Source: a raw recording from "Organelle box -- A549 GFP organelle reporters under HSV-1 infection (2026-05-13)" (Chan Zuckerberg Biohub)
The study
Live A549 human lung adenocarcinoma cells, each well carrying one GFP-tagged organelle marker, are left uninfected or given mCherry-tagged herpes simplex virus 1 (HSV-1) at MOI 3 and imaged by spinning-disk confocal every 3 h.

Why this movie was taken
It is one of 15 infected fields (well B4) for the VPS35 marker; 9 uninfected fields (well A4) are the comparison. The collection records organelle reporters with and without virus; nobody chose this field for what it shows. Top left: GFP-VPS35 (retromer/endosomes), maximum projection that may not span the whole cell depth. Top right: label-free phase, one plane. Bottom left: viral mCherry, which fills infected cells, one plane. Bottom right: Hoechst (DNA), one plane. Eight frames at 0, 3, 6, 9, 12, 15, 18 and 21 h after virus addition; 0.352 µm per pixel. Contrast is fixed, gamma 0.7; the brightest parts can saturate. Bleaching, drift and focus are uncorrected. Cells can move, divide or detach unseen between frames, and fields of one well may overlap and are not independent replicates.

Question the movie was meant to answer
Do the VPS35 signal, cell shape, nuclei and viral mCherry signal change over 21 h after virus is added, and if so when and in which cells?

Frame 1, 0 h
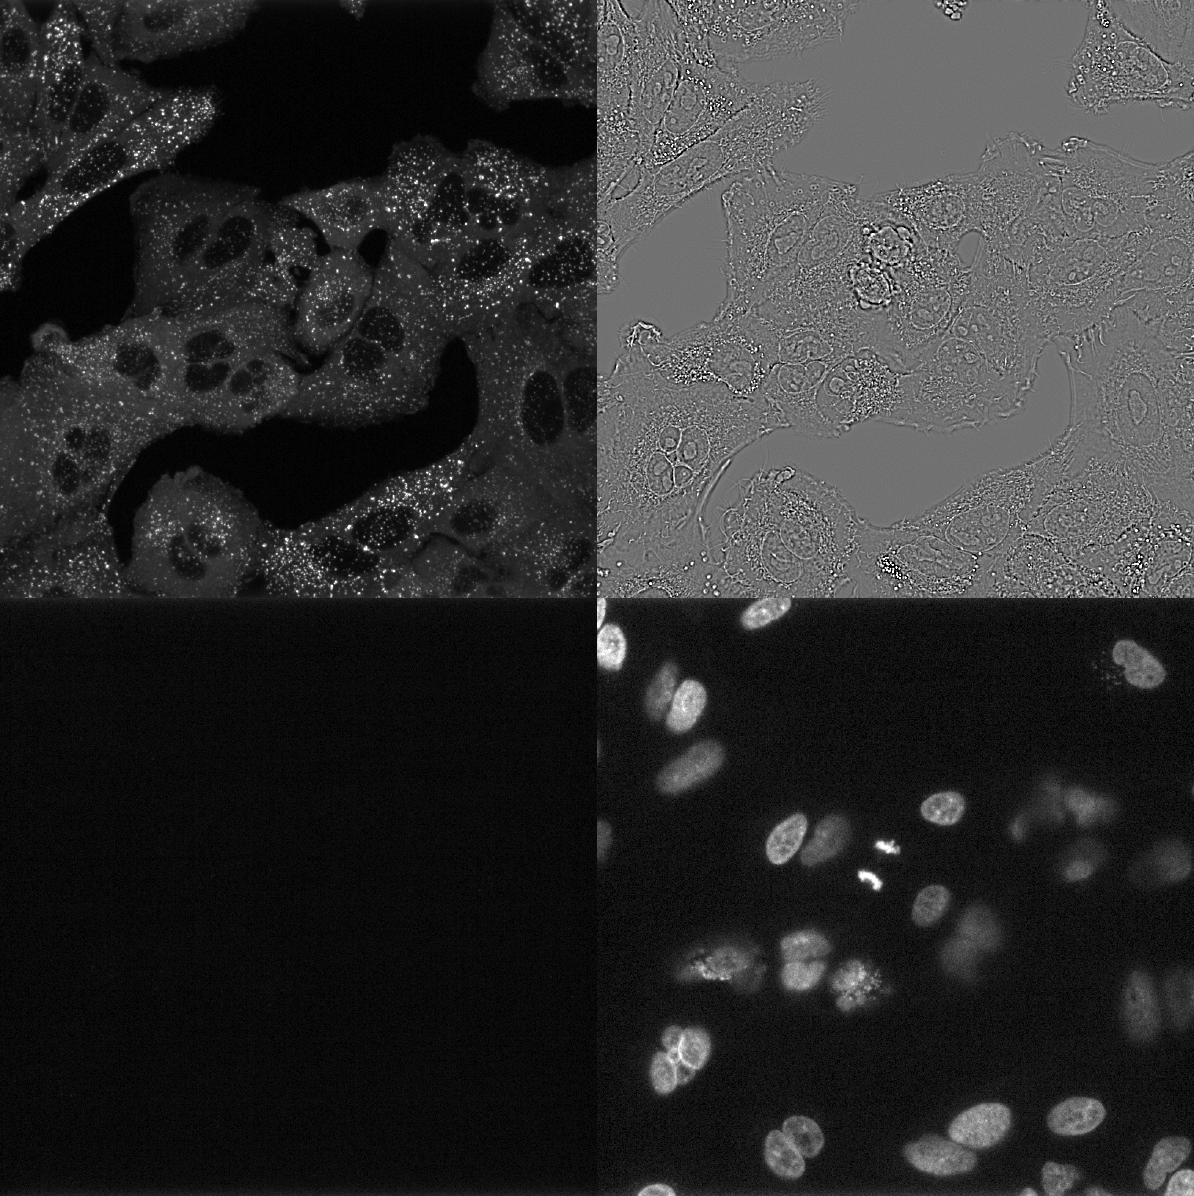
These A549 cells are spread, flattened lung epithelial cells in which VPS35, the core of the retromer complex, marks endosomes. Retromer is recruited from the cytosol onto endosomal membranes, where it sorts receptors back to the Golgi or plasma membrane rather than to lysosomes. Accordingly, GFP-VPS35 forms many small puncta over a diffuse cytosolic pool and is largely excluded from nuclei. Puncta number and brightness already differ between neighbours, so each cell is best compared with itself.

HSV-1 has just been added. From other work, its capsids travel to the nucleus, where viral genes are transcribed, DNA replicates and new capsids assemble; later envelopment draws on Golgi and endosomal membranes, a possible route to altered retromer. At MOI 3 most cells should meet virus, though not in equal doses.

No cell shows mCherry above background, as expected before viral gene expression; this cannot tell us which cells have taken up particles. The sheet looks healthy and adherent, with broad lamellae and open gaps. One cell is in late anaphase or telophase, with two compact chromatin masses inside paired rounded bodies. Several cells carry paired or multilobed nuclei, and a few have Hoechst-positive specks around the nucleus, perhaps dye in lysosomes or DNA fragments. These irregularities therefore predate any viral effect.

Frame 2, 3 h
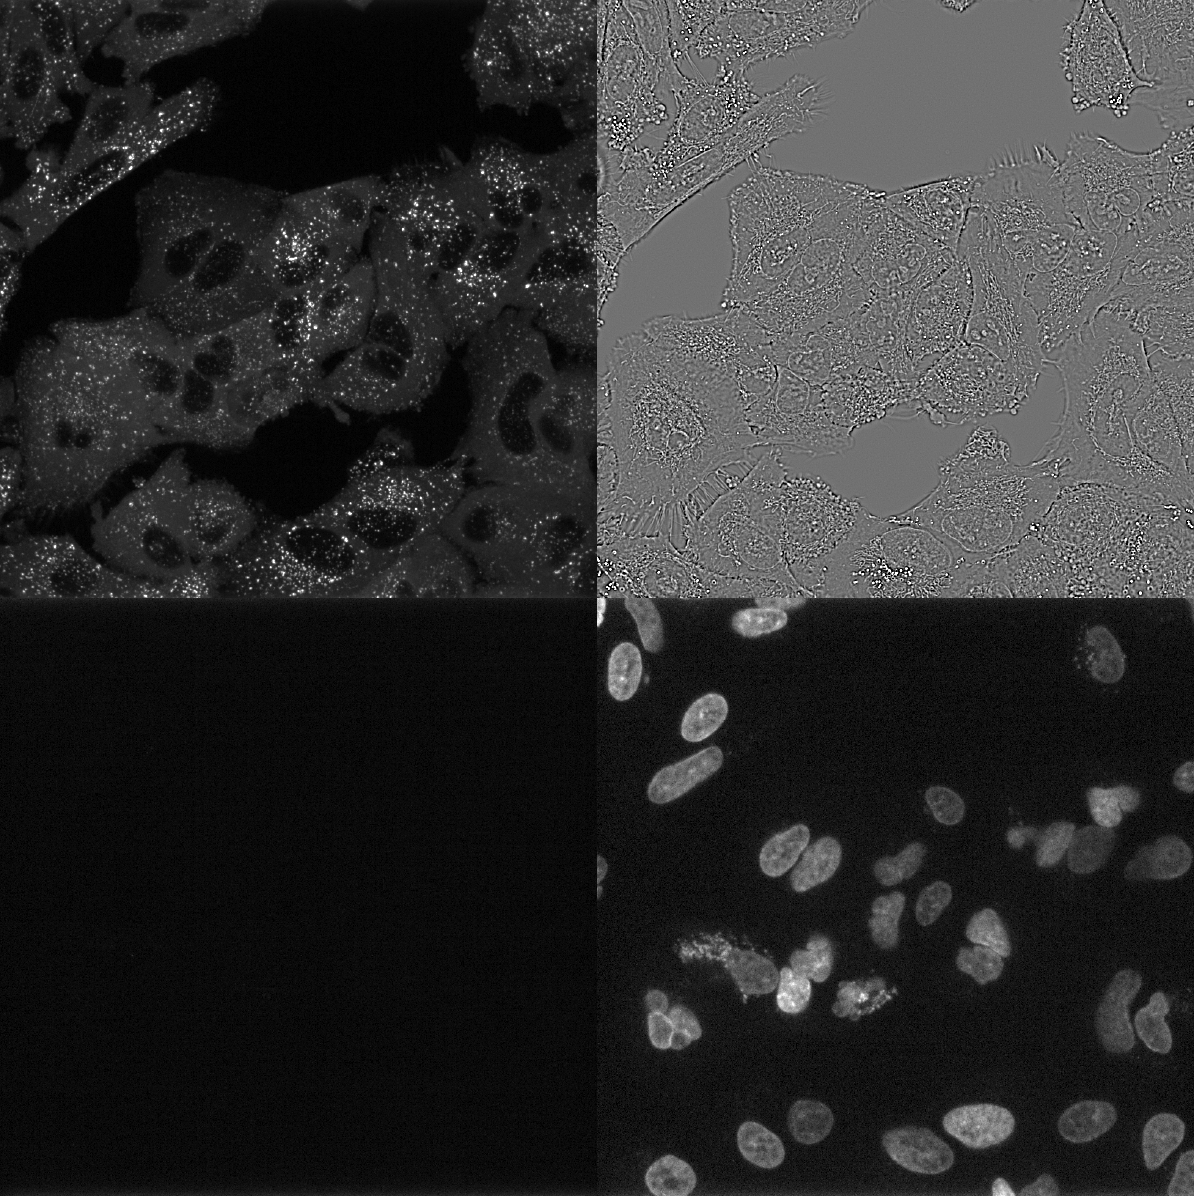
The sheet is still behaving like ordinary migrating, dividing epithelium, with no sign yet of a viral programme. mCherry stays at background in every cell. HSV-1 immediate-early transcription can begin within 3 h in other work, so this probably means the reporter has not accumulated detectably, not that entry failed.

The dividing cell has finished mitosis. Its two compact chromatin masses have decondensed into a pair of dimmer, lobed nuclei, and the rounded daughters have flattened back among their neighbours. Bright VPS35 puncta now crowd beside these nuclei, probably because endosomes regather around the centrosome-Golgi region after division, though cell movement and overlap in the projection could contribute. Elsewhere VPS35 remains punctate over a diffuse pool, without a shared shift.

Cells also extend and retract edges, reshaping the gaps. In one cell the Hoechst specks now stretch well away from the nucleus, favouring dye-loaded cytoplasmic vesicles over nuclear fragmentation. Many nuclei look sharper, mostly a focus change.

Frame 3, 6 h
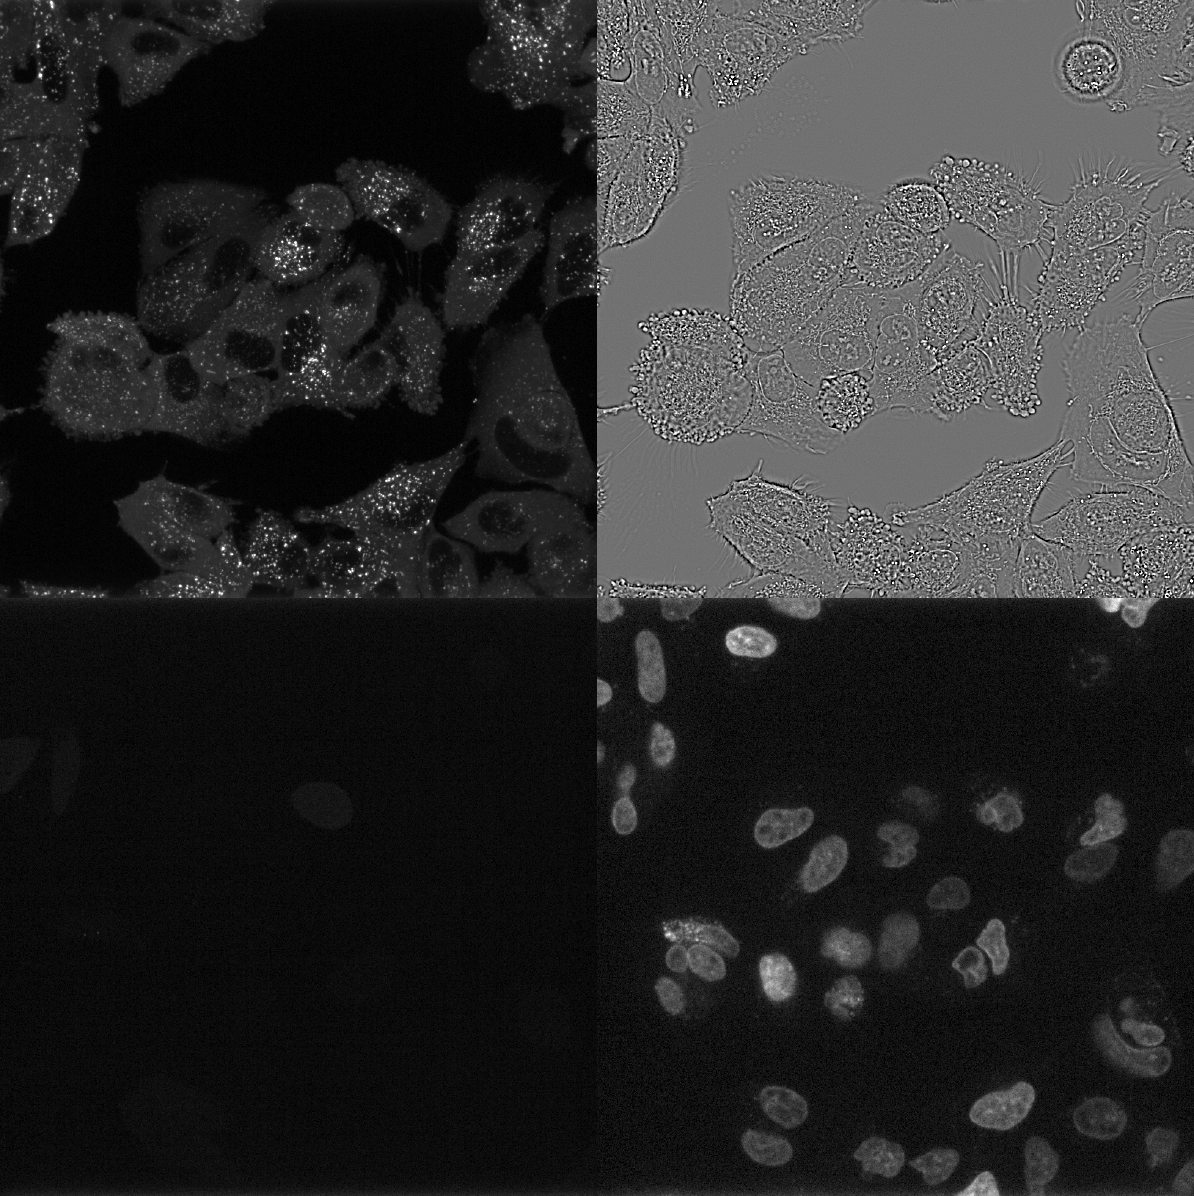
The infection has become detectable: a few cells now make enough viral mCherry to rise just above background. The clearest are a rounded cell beside the neighbour with dense VPS35 puncta and two cells at the left edge; about four more, including a large cell in the lower sheet and a fully rounded cell, are barely above it. Viral gene expression is therefore uneven; in other work its onset differs by more than 3 h between cells under a common infection protocol (PMC5671993).

Contraction is much more widespread than mCherry. Many spread cells have drawn in their lamellae, developed blebbed margins and left retraction fibres, and cell cover has dropped from about 74% to 57% of the field while under a tenth of the cell area is detectably mCherry-positive. Uninfected fields spread further over the same hours, so the contraction probably follows from adding virus, through early viral effects on actin and adhesion or something in the inoculum.

VPS35 puncta are about a third sparser than at the start, against 7–16% in uninfected fields. Thicker, contracted cells may blur some. The mCherry-positive rounded cell looks diffuse with few puncta. Several nuclei are smaller or more folded, and one has a dark centre with peripheral Hoechst, perhaps an early replication compartment or a fold.

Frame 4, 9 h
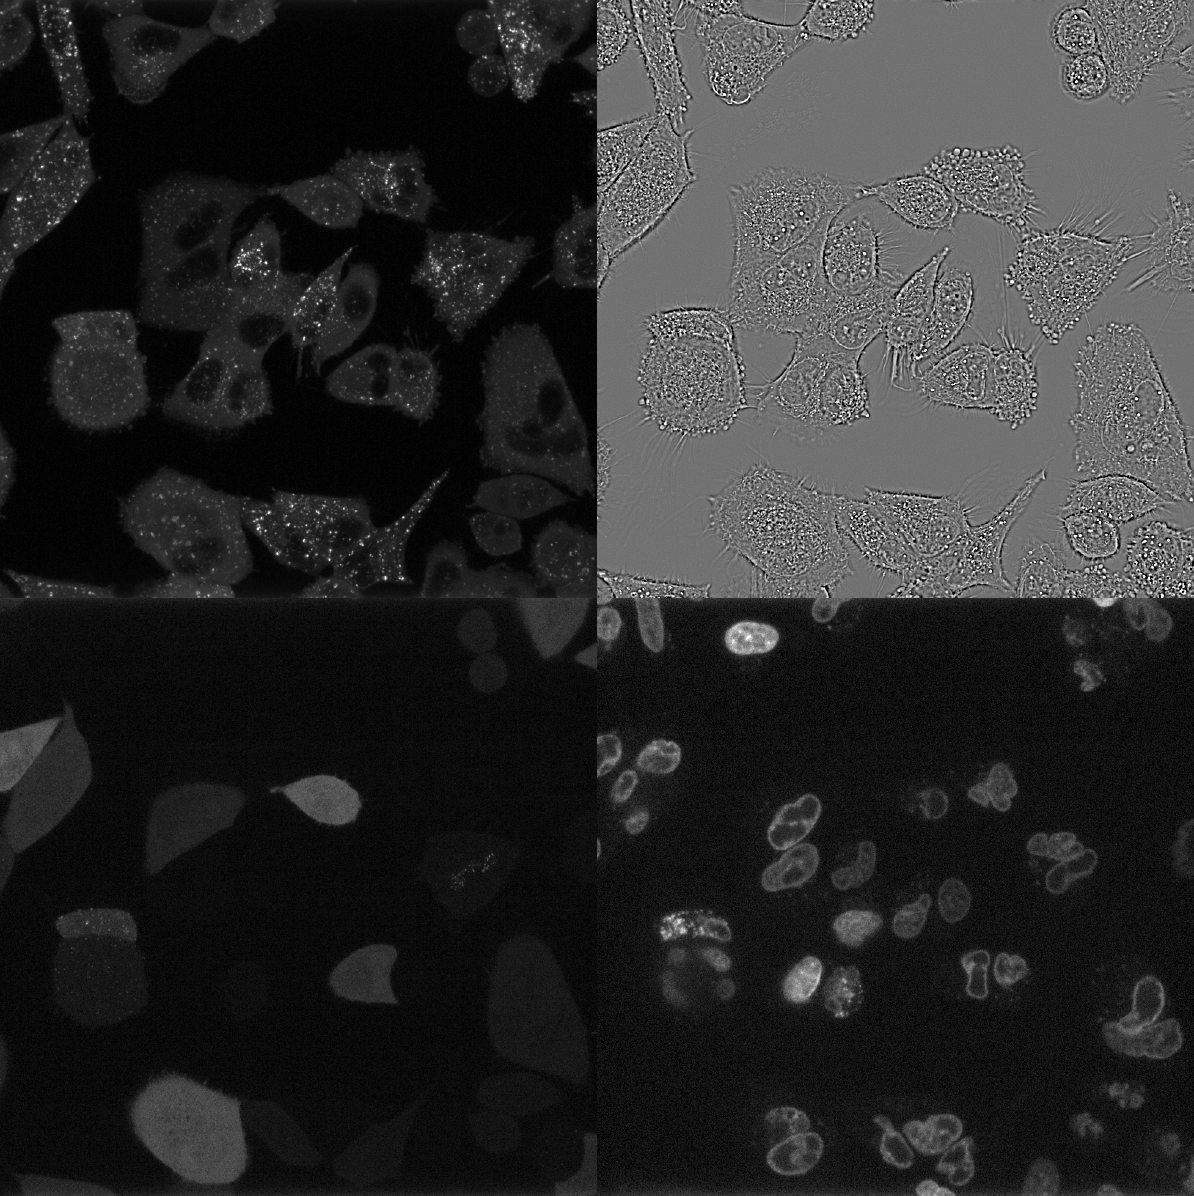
Infection has moved from first detection to an active nuclear programme in many cells. mCherry has risen sharply in the two left-edge cells, the formerly rounded cell and a large cell in the lower sheet; about two thirds of the cell area is now above background and the rest is not, so expression is unsynchronised. One cell carries mCherry specks beside its nuclei, and two contracted neighbours at the left carry finer ones, possibly vesicular accumulation or autofluorescence.

Many nuclei now confine Hoechst to a rim and internal strands around dark interiors, probably because expanding replication compartments push host chromatin aside; in other cells those compartments grow roughly tenfold between 6 and 11.5 h (PMC6832731). This includes some mCherry-low cells, suggesting the reporter can lag. Two bright, mCherry-negative nuclei keep filled chromatin, as nuclei in uninfected fields do, arguing against focus alone.

The sheet is still retracting, to about 47% of the field, and some island cells become spindle-shaped. VPS35 stays on puncta, but their density is about half that at the start, and mCherry-low cells share the loss; uninfected fields keep over four fifths. The formerly rounded cell has elongated yet still has few puncta, so rounding alone did not hide them. The fully rounded cell at 6 h is replaced by two small rounded bodies, both faintly mCherry-positive; a division is likely, though no condensed chromosomes were caught.

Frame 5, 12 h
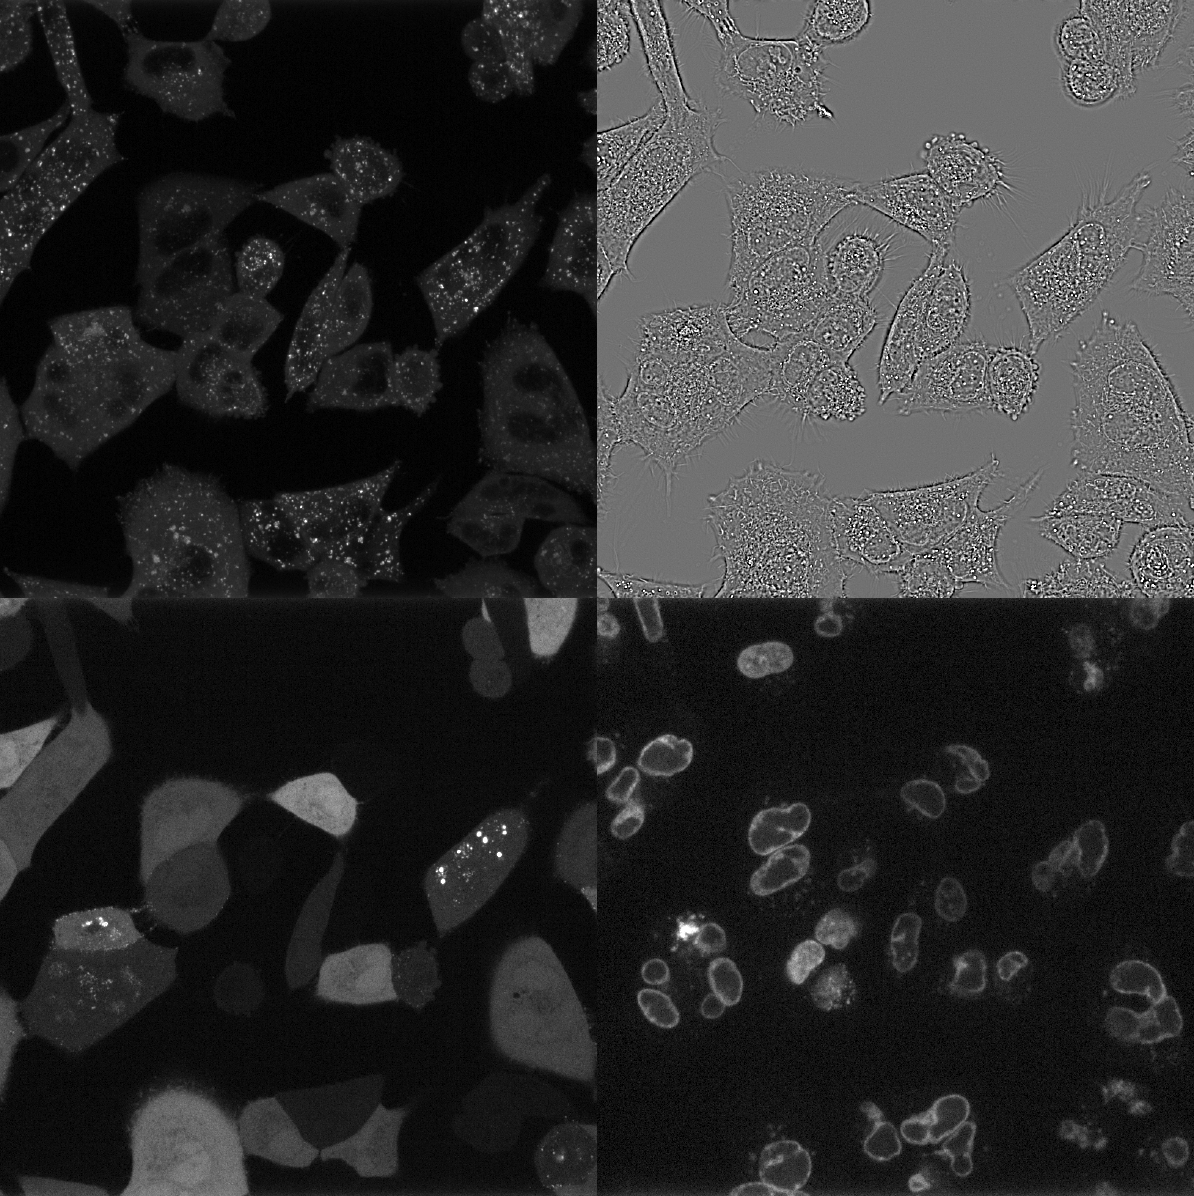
Infection is now advancing through most of the sheet, though still out of step. About 90% of the cell area is above mCherry background; the large cell in the lower right of the sheet has risen about fourfold, and others nearby have followed. Many nuclei have opened into smooth Hoechst rims with fewer internal strands, consistent with replication compartments still enlarging; nuclei in uninfected fields stay filled. The upper cell with filled chromatin remains mCherry-negative, which supports that link; the rounded, bleb-edged cell at the top of the island has a rimmed nucleus but almost no mCherry, so the reporter can still lag.

In the speckled cell, mCherry has collected into large globules over a rising diffuse pool. Another cell has bright mCherry deposits beside its Hoechst-loaded mass, where VPS35 signal now also forms a broad patch. This suggests a gathered endolysosomal compartment, although Hoechst bleed-through could add to the patch; virus assembly sites cannot be inferred.

Contraction is not one-way: the retracted left-hand cell has respread broadly while two island cells rounded. The paired rounded bodies have not flattened, yet their mCherry is still rising, so they are alive and making viral protein. VPS35 puncta hold at about half their starting density. In the strongly mCherry-positive lower cell they have become brighter but not more numerous, so a cell can express virus strongly with retromer still on endosomes.

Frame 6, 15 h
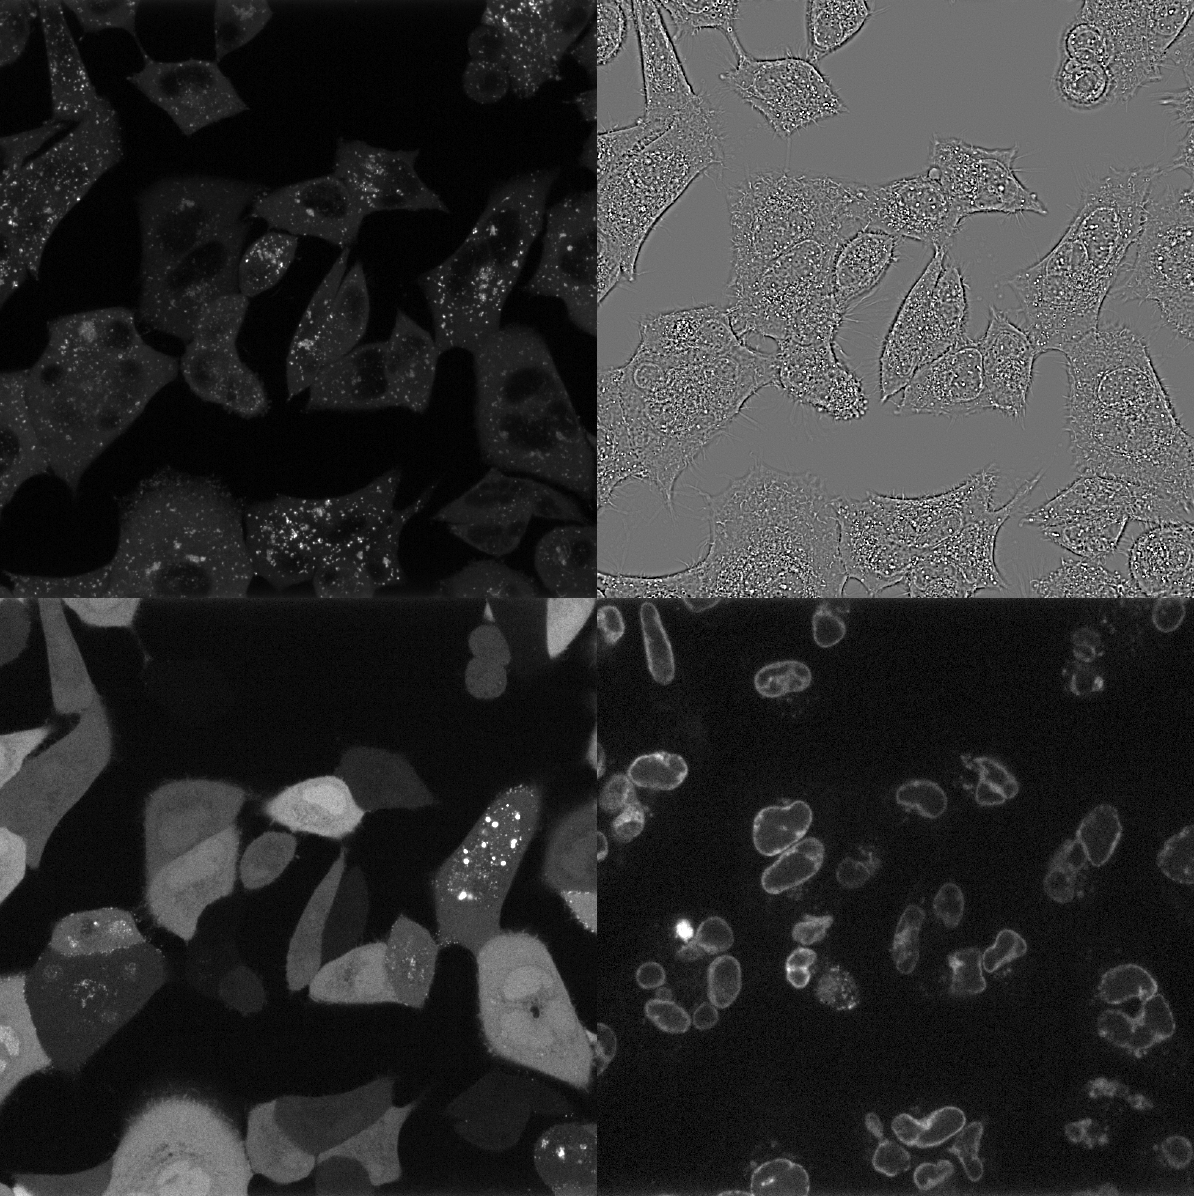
Viral expression is spreading into the late cells and strengthening in the early ones. The upper cell with filled chromatin now has a nucleus hollowed into a rim and strands, with mCherry barely above background, and two filled nuclei in the island have changed similarly. This supports staggered infection, with nuclear remodelling preceding strong reporter signal; nuclei in uninfected fields do not hollow at any time, so focus is an unlikely cause.

In several of the strongest cells the nuclei now stand out brighter than the cytoplasm in mCherry. The reporter may be retained there, or the enlarged, organelle-poor nuclei may simply offer it more volume.

Most of the rounded cells are flattening again: the bleb-edged cell has become polygonal, and two others have spread or elongated as their mCherry rose. Rounding here was therefore reversible rather than early death. The paired bodies stay round, but each now shows a thin Hoechst ring or arcs and more mCherry, so they look like living infected cells. In the speckled cell the globules have multiplied, and fine specks line its margin; these could be surface virus or vesicles.

VPS35 puncta continue to thin out, to just under half the starting density, although the cells are no longer contracting. In some cells the remaining signal gathers into coarse clusters, notably in a spindle-shaped cell and the large lower cell.

